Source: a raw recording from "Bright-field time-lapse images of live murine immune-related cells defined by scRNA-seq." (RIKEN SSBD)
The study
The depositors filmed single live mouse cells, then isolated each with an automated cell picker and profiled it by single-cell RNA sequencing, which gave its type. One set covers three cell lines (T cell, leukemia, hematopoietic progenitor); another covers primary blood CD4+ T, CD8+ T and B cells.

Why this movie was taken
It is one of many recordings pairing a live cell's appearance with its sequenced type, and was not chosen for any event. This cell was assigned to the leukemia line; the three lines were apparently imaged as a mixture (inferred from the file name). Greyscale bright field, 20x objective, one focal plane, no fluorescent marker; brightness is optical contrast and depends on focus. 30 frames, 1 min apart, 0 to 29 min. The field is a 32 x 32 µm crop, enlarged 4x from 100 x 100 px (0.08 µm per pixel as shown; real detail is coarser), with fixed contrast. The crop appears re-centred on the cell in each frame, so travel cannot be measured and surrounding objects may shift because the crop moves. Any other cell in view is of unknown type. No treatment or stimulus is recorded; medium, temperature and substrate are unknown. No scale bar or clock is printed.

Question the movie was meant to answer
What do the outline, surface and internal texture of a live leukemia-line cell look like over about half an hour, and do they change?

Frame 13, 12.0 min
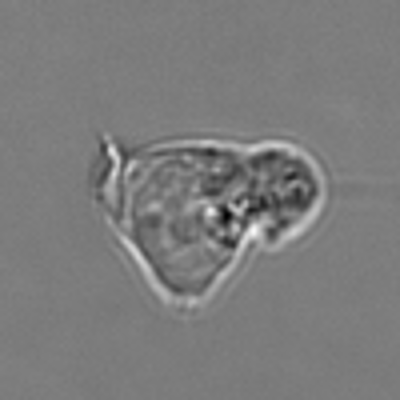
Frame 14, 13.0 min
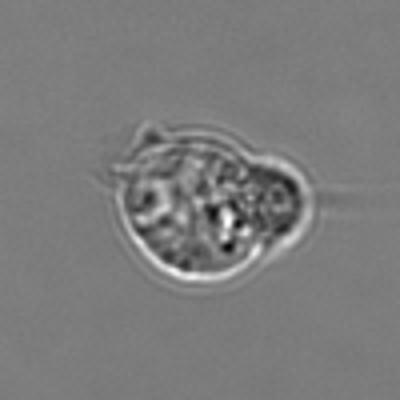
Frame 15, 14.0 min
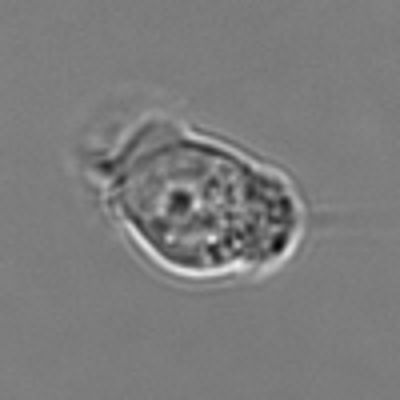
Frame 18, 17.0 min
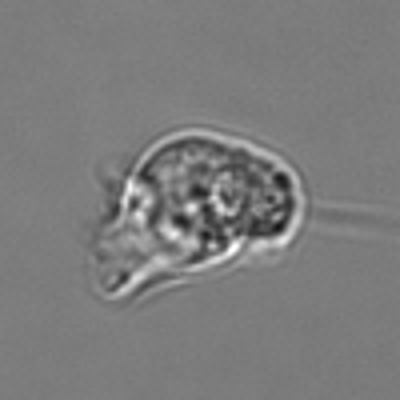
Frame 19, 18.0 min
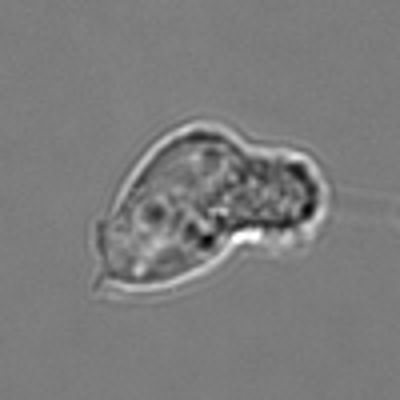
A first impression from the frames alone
Dominant protrusions alternate from one side of the front to the other while the rear track stays straight. Seen: with the cell's sides defined facing outward travel, the main protrusion is on the right at 10 min, left at 12 min, right at about 14-15 min, left at 17-18 min, and right at 20-22 min. That makes about five successive swaps at roughly 2-3 min intervals. The trailing strand stays nearly straight, so this steering hardly bends the path of the rear. The notes describe local competition between sites but not an ordered alternation. Established knowledge: Dictyostelium often alternates right and left pseudopods during persistent crawling. Inference: short-lived local inhibition or membrane depletion after each protrusion could favour the other side and keep the unstimulated cell on a straight course. The sequence is short, and two sites are active at once at 15-16 min.

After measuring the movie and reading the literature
Crawling leukemia cell's front swings side to side
In one crawling mouse leukemia-line cell the front pushed out on one side and then the other two to four times in 12 minutes, depending on how the sides are drawn, and this is no more orderly than chance.

What speaks against the claim comes first. Ordered alternation needs (a) more regular side changes than chance, (b) separately counted protrusions that could repeat on one side, (c) repetition in other crawlers and (d) frames every few seconds. Test (a) found no excess in 0 of 60 scorings of 1 cell, though it is weak; (b) and (d) cannot be done at one frame per minute; (c) found 0 of 5 movies, with one comparable cell.

The cell polarizes by about 4-7 min and crawls to the image left, with a granular rear lobe and a thin strand behind. Protrusions do appear on both sides of the front. Scored about the horizontal, the furthest protrusion is right in frames 11-16, left in 17-20, right in 21-23: two swaps. Scored near the cell's own track, which tilts 10.5 deg over these frames, there are four, in most cases in the reader's order. So the reader's sequence is one fair scoring among others. It turns on frame 13, where the body bulges left while a ruffle stays right. Even four swaps is no more than shuffled labels give. Nor is persistence secure: P = 0.018 on the horizontal becomes about 0.12 on the tilted axis. A steady 2-3 min alternation would give a similar number of swaps, so the count cannot exclude one.

The path could be rebuilt from faint background texture. The rear advanced 42 um over frames 3-23. In the reported window it strayed 0.79 um rms from a line, the body 1.54 um. The rear is thus straighter than the front, as reported, but it does follow the protruding side weakly (r = 0.48, n = 12). The path shows no zigzag order (6 sign changes of 11). A 9-10 min swing is hinted at by two measures and not by a third.

In plate9_84 side changes are 7 of 11 against 5.8 expected, at angles near noise.

Cropping and enlargement could not make the side changes. Frame choice, axis choice and one-minute sampling could make them look ordered or hide order.

Nearest in print is the zigzag turning of freely crawling microglia, including a mouse line. Alternating pseudopods in Dictyostelium run at about 15 s. What is new here is only the cell line, in one cell. Inhibition and membrane depletion are untested. No source paper was found.

Conclusion: side-switching is seen; order, mechanism and a course-keeping role are not shown. Filming many crawlers at 2-5 s would decide.

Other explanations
1. Ordered right-left alternation from short-lived local inhibition or membrane depletion (first reader). For: near the local track axis (+8 deg) all 12 settings give four swaps, most in the reader's order. Against: runs such as 2,1,3,5,2 are uneven; never above chance; body bulge and ruffle are mixed at frame 13. Also, merging same-side frames into one episode makes episodes alternate by definition, so the claim needs separately counted protrusions that could repeat on one side. Path order was tested and shows no zigzag: turn sign changes 6 of 11 from frame 10, 10 of 20 overall. About 0.1.
2. Slow swing of about 9-10 min. For: runs 4,4,6,4,3 on the horizontal axis; p = 0.005 and 0.03 on two outline measures. Against: two cycles, chosen after looking, p = 0.23 by area, axis-dependent. About 0.1.
3. Undersampling. Neutrophil and Dictyostelium pseudopods grow for about 5-12 s against 60 s frames, so many may be missed. Cannot be excluded; compatible with the main explanation.
4. Processing. Re-centring hides travel but cannot make a left-right shape difference; 4x enlargement adds no detail; no averaging was done. One focal plane hides raised ruffles, and strong focus or height change affects frames 22-24. The choice of frames 11-23 and of axis does change the count. About 0.05 as the main cause.

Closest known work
Nearest: PMC3110194 (passages opened), zigzag turning of freely crawling rat microglia and a mouse microglial line (MG5) without a cue. Same: an unstimulated mouse immune-lineage line; persistence with small reversing turns; tail-like rear. Table 1 lists about 2.0 min (I take it as the inter-turn interval; the header symbol is lost) and a zigzag preference of 1.6 for MG5. Differs: cell type, 15 s frames, centroid turns, many events. Left as new here: only the cell line, in one cell, without significant order.
PMC2668753 (opened): Dictyostelium split pseudopods alternate about 3 times more often than they repeat; interval 15.3 s.
PMC7725310 (opened): pseudopod kinetics in Dictyostelium, neutrophils and others; a growing pseudopod inhibits a second.
PMC10553818 (opened): local negative feedback on Rac at the HL-60 front; a possible mechanism, untested here.
PMC9090490 (opened): mouse CD8 T cells in 3D, about 100 s front-widening and uropod cycle; not a left-right alternation.
PMC3310873, PMC2920832 (abstracts): models of alternating pseudopods. PMC5614560 (abstract): HL-60 protrusions and direction changes.

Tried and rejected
- Persistence of side as the headline (P = 0.018): withdrawn, because a 4-8 deg tilt toward the local track removes it and a round T cell also shows few swaps.
- First 36-setting sweep: 24 gave 2 swaps, 12 gave 4; superseded by the 60-scoring sweep, which identified axis tilt as the reason.
- Crop-path turns as zigzag: 10 of 20 and 6 of 11, no excess.
- Registration with a 25 px search reached its limit at 26->27 and was weak at 24->25; replaced by all-pairs fits. Paths of plate16_77 and plate9_26 were not fully connected and were not used.
- Strand fit before frame 9 is mostly no better than background; not used.
- Correction of my earlier draft: the comparable crawler is plate9_84, opened in a check (folder other4), not plate4_46 (folder other3).

